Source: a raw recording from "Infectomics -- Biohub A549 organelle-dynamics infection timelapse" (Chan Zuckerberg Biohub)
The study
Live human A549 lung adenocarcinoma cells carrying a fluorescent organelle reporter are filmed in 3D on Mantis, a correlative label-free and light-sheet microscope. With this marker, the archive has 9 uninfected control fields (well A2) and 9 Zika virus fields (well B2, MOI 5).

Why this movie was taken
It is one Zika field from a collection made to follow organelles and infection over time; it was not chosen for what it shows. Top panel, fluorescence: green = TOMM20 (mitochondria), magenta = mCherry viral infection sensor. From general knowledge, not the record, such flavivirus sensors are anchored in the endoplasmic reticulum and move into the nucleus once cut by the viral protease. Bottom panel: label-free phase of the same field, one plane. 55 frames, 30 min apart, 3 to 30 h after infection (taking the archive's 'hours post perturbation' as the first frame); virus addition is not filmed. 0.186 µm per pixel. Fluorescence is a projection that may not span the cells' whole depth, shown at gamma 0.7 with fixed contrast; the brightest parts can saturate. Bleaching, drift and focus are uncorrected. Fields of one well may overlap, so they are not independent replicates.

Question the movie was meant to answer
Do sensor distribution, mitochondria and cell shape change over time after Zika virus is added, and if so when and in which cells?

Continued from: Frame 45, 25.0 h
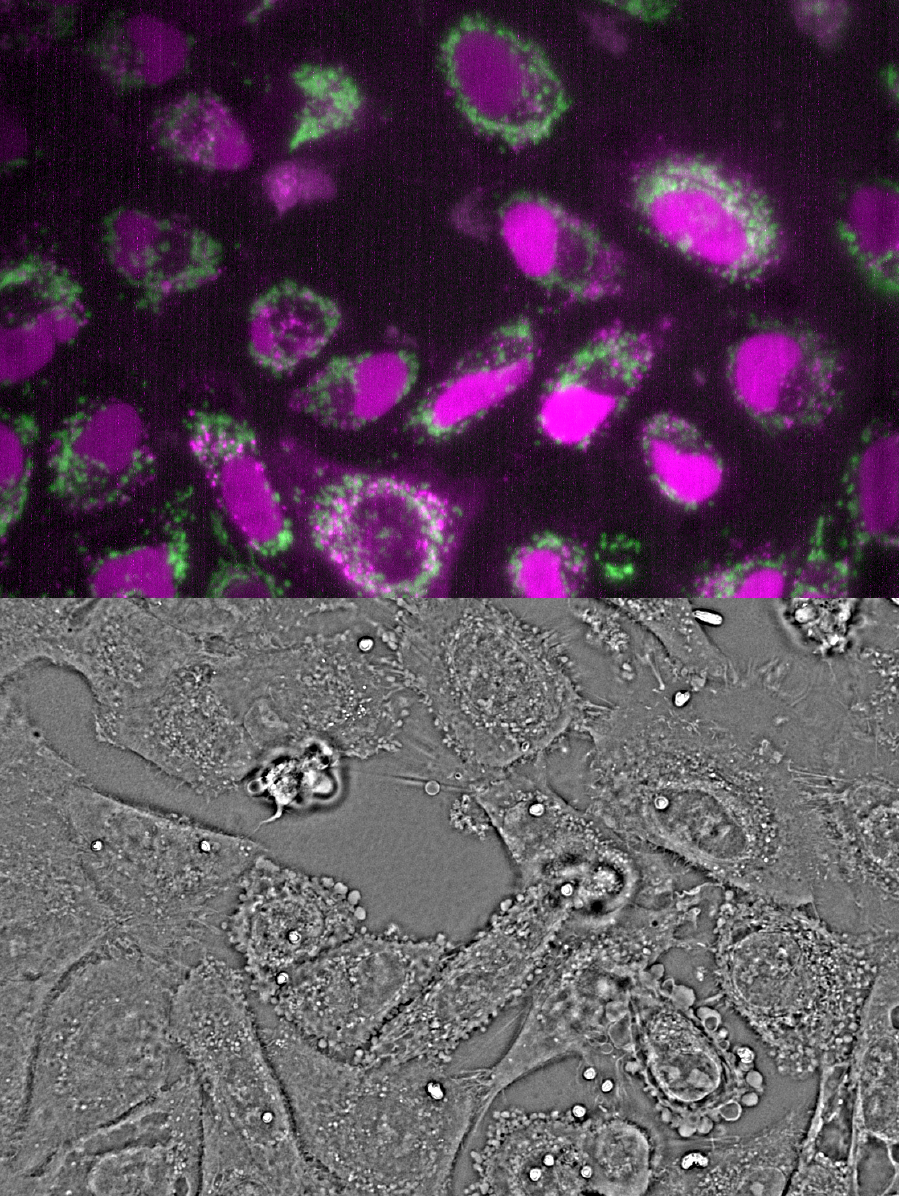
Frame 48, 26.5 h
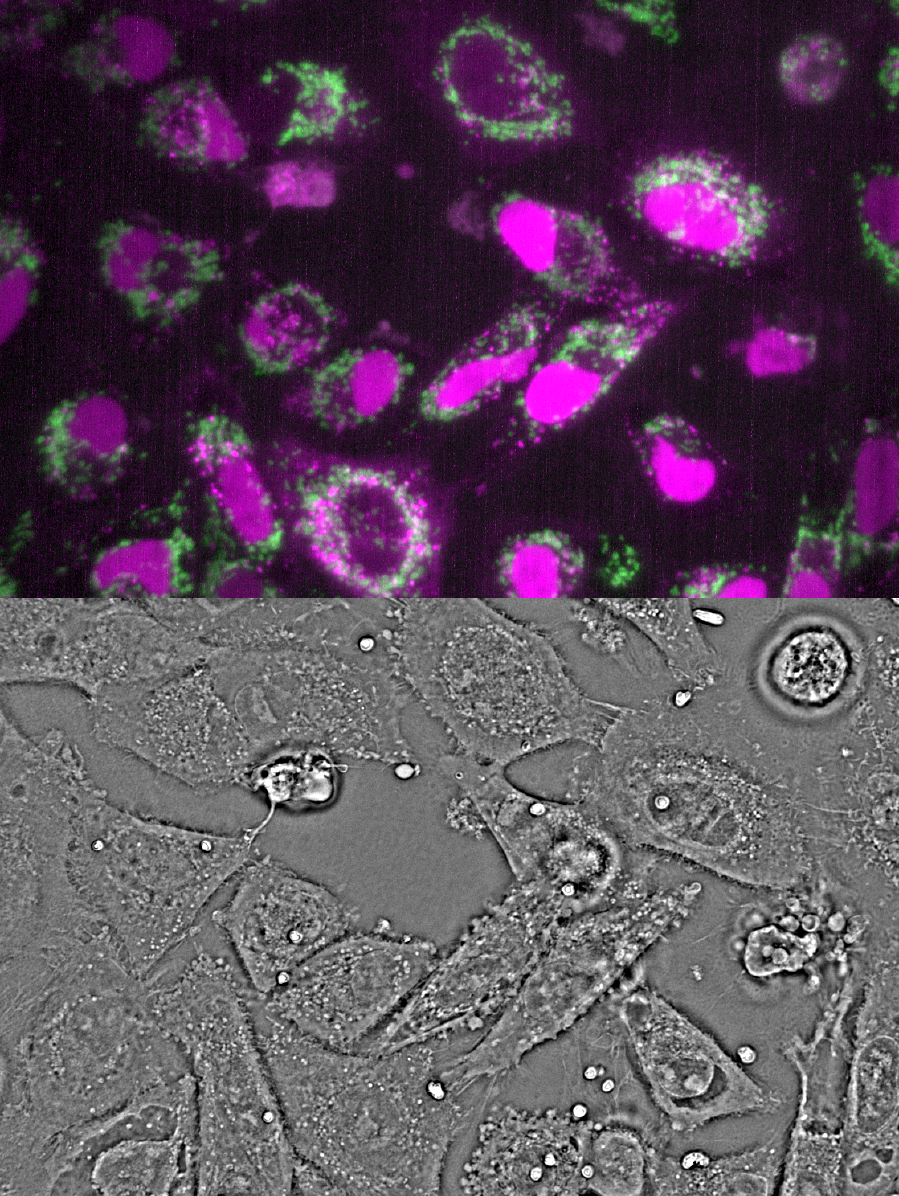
A nuclear-bright cell at the right dies while its lower-left neighbour, the lower-right cell, repeatedly recovers from similar contraction. The dying cell begins pulling in at 25.5 h, is rounded with balloon blebs by 26.0 h, and by 26.5 h is a shrunken, lobed body with little TOMM20 signal and a smaller, irregular sensor pool. It had filled its nucleus without dividing. This resembles the earlier apoptosis-like collapses; Zika is a plausible cause, but caspase activity is not reported.

The lower-right cell flattens at 25.5 h, blebs again at 26.0 h and is flat at 26.5 h, keeping its indented, sensor-filled nucleus. Repeated actomyosin contraction and relaxation probably drives this, so large blebs alone do not predict death.

The body at the upper right, a bleb cluster since about 20.0 h, becomes a smooth sphere by 26.0 h. After so many hours without respreading, swelling of a dead cell is far likelier than mitosis.

The lower-left rim cell smooths its margin, but its nuclear sensor pool stays indistinct, so contraction alone no longer explains that change. The dim-nucleus ring cell still shows no clear cleavage.

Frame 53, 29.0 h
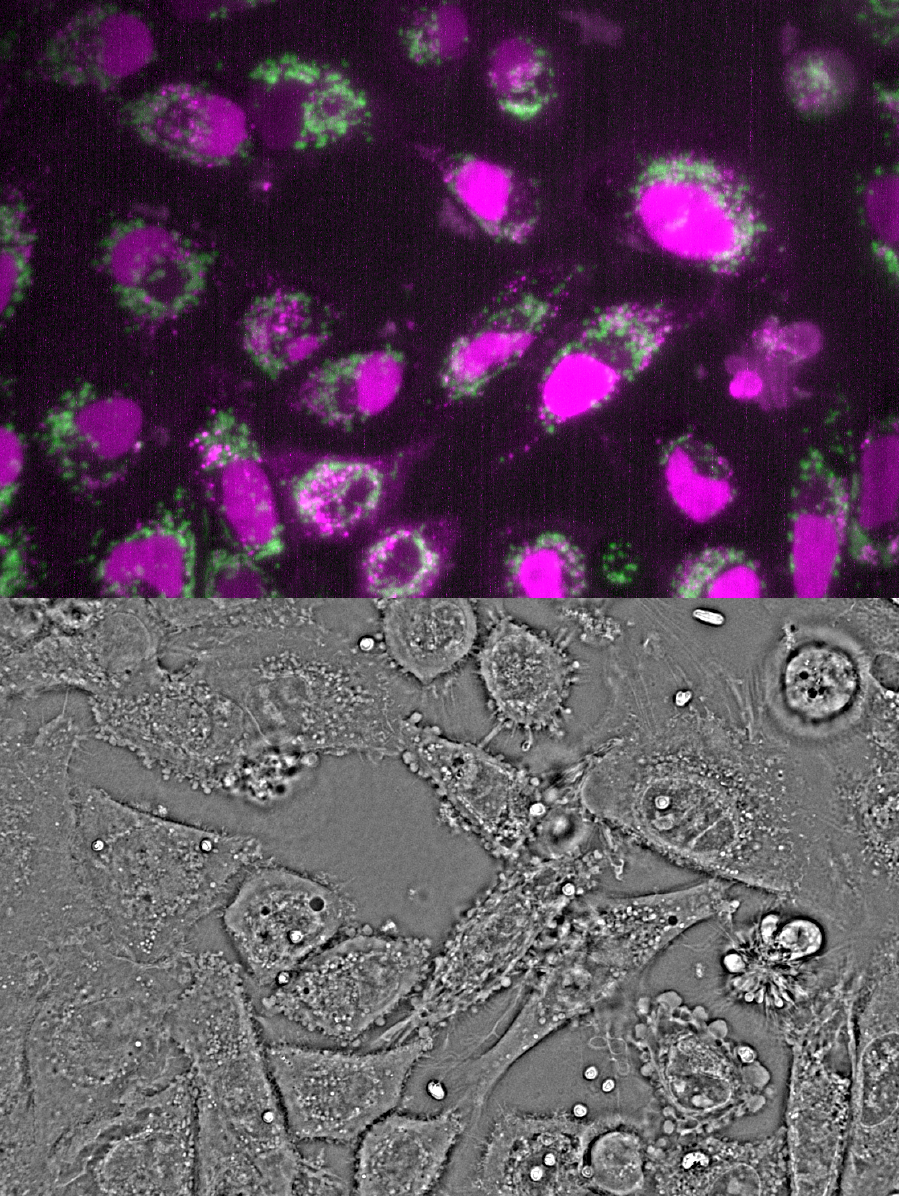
Two divisions side by side offer a useful test of the sensor. The lower dim-nucleus ring cell tapers at 27.5 h, is a sphere with scattered mitochondria at 28.0 h and a separated pair at 28.5 h. By 29.0 h both daughters have smooth margins, yet their nuclei stay dim inside rings of TOMM20 and sensor, at about 0.4 to 0.5 of the cytoplasmic level. A large cell at the upper edge, whose nucleus had held more sensor than its cytoplasm hours before, rounds by 27.0 h and is a separated pair by 28.5 h. Its daughters' nuclei exceed twice their cytoplasmic level by 29.0 h. Division therefore passes on whatever soluble sensor the mother already had; it does not free sensor by itself. Daughters in uninfected fields stay dim too, so most of the ring cell's sensor is probably still membrane-held.

The dead upper-rim body swells into a sphere, then loses its sensor between 28.0 and 28.5 h, leaving granular debris, probably secondary necrosis with membrane rupture. The upper-right sphere stays round and undivided, as expected of a dead cell. The lower-right cell blebs again at 29.0 h with its nuclear sensor retained.

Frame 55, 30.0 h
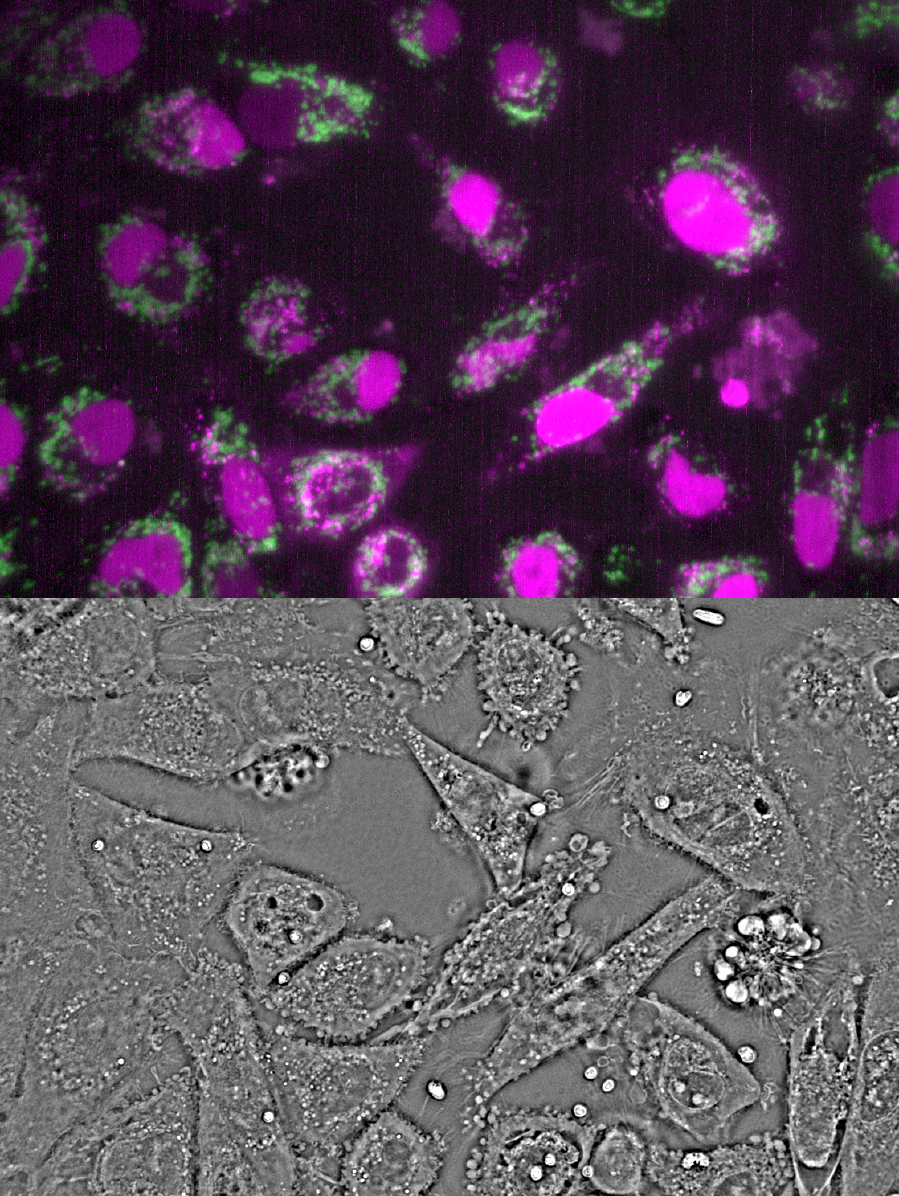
The upper-right sphere ruptures, the end of a death that began as a bleb cluster. It is still refractile at 29.5 h, with weaker TOMM20, but by 30.0 h phase shows only a flat granular remnant that has lost its diffuse sensor and keeps a few puncta. Soluble contents probably escaped through a failed plasma membrane, as in the earlier upper-rim body.

Living cells still recover from contraction. The lower-right cell blebs through 29.5 h, then lies flat with a smooth margin and its indented nucleus still full of sensor. The nuclear-bright cell on the gap's right rim also loses its blebs and tapers.

The two recent daughters keep dim nuclei inside TOMM20 rings about 1.5 h after separating, strengthening the view that division alone does not fill nuclei.

By 30 h, sensor redistribution is widespread but uneven, consistent with unequal viral protease activity. In uninfected fields of the same experiment nuclei stay dim to the end, and two of them searched at intervals show no lasting bleb clusters, so both changes go with the infected well. Survivors keep mitochondria, but TOMM20 covers about a third less area than at the start, whereas its cover grows in uninfected fields; loss of cells and crowding contribute to that contrast.

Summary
Dividing, motile A549 cells move the sensor from ER-like cytoplasmic membranes into nuclei, and a few then die. At 3.0 h, TOMM20 marks dense mitochondrial threads and most nuclei are dim. Divisions at 3.5 h, 6.5-8 h and around 10-12 h give daughters with only modest nuclear sensor at first, much as in uninfected fields. Nuclear sensor then climbs over hours in divided and undivided cells alike: first in the upper-rim cell (from about 7.5 h, clear by 9.0 h), then in two undivided cells right of the gap (from 10.5 h), and in two ring-bearing cells from 12.5 to 19.5 h. Release from the ER, probably by viral protease, explains this best. Rounded zones indenting nuclear-bright nuclei appear from about 13 to 19.5 h. Apoptosis-like collapse starts at 20.0 h and hits several cells by 26.5 h, with rupture at 28.5 and 30.0 h. Other contracting cells respread repeatedly. By 30 h most nuclei are sensor-bright, but the daughters of one late division stay dim. Mitochondria persist as sparser networks; their dimming up to about 25 h is shared with uninfected fields, so much of it is probably bleaching.

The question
Largely answered. Sensor distribution changes: nuclei are mostly dim at 3.0 and 7.5 h, mixed at 12.5 h and mostly bright at 24.0 and 30.0 h. The cleanest cases are five undivided cells: the upper-rim cell before its division, the two cells right of the first daughters, and the two ring-bearing cells. The dim-nucleus lineage is the main exception, and the sensor-poor cells cannot report. In four uninfected fields the sensor stays with the mitochondria-rich cytoplasm throughout (spatial correlation about 0.6 at 30 h, against 0.1 in this and one other infected field), and daughters followed for about five hours keep dim nuclei. Shape changes begin early, but reversible blebbing also occurs in uninfected cells; lasting collapse begins at 20.0 h and was not found in the two uninfected fields searched at intervals. TOMM20 cover falls by about a third here and grows there. Zika is therefore the likely cause of the sensor shift and a plausible cause of death, though each condition has one well and viral protein is not confirmed.

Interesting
1. Many sensor-bright nuclei lie beside, or are indented by, a rounded cytoplasmic zone rimmed by mitochondria, from 13-19.5 h to the end. In other work, Zika replication vesicles cluster at the microtubule-organising centre on one side of A549 nuclei (PMC13288479), so this could be a replication factory or an enlarged centrosome-Golgi region. I am confident of the shape, not the cause. Staining for dsRNA, NS3, Golgi and γ-tubulin, with electron microscopy, would separate these.

2. Two divisions end at 28.5 h with opposite outcomes: the dim-nucleus cell's daughters stay dim, while the upper-edge cell's daughters hold twice as much sensor in nucleus as cytoplasm by 29.0 h. Division seems to pass on soluble sensor that already exists, not to release it; dim uninfected daughters agree. An uncleavable sensor and protease inhibition would test it.

3. Some sensor-bright cells contract, bleb and respread several times, while others die within an hour of contracting. Nuclear sensor and blebbing therefore do not by themselves predict death; the trigger may be caspase activation in some cells. The reversibility is clear, the mechanism a guess. A live caspase-3 reporter, with caspase or ROCK inhibitors in both infected and control wells, would test it.

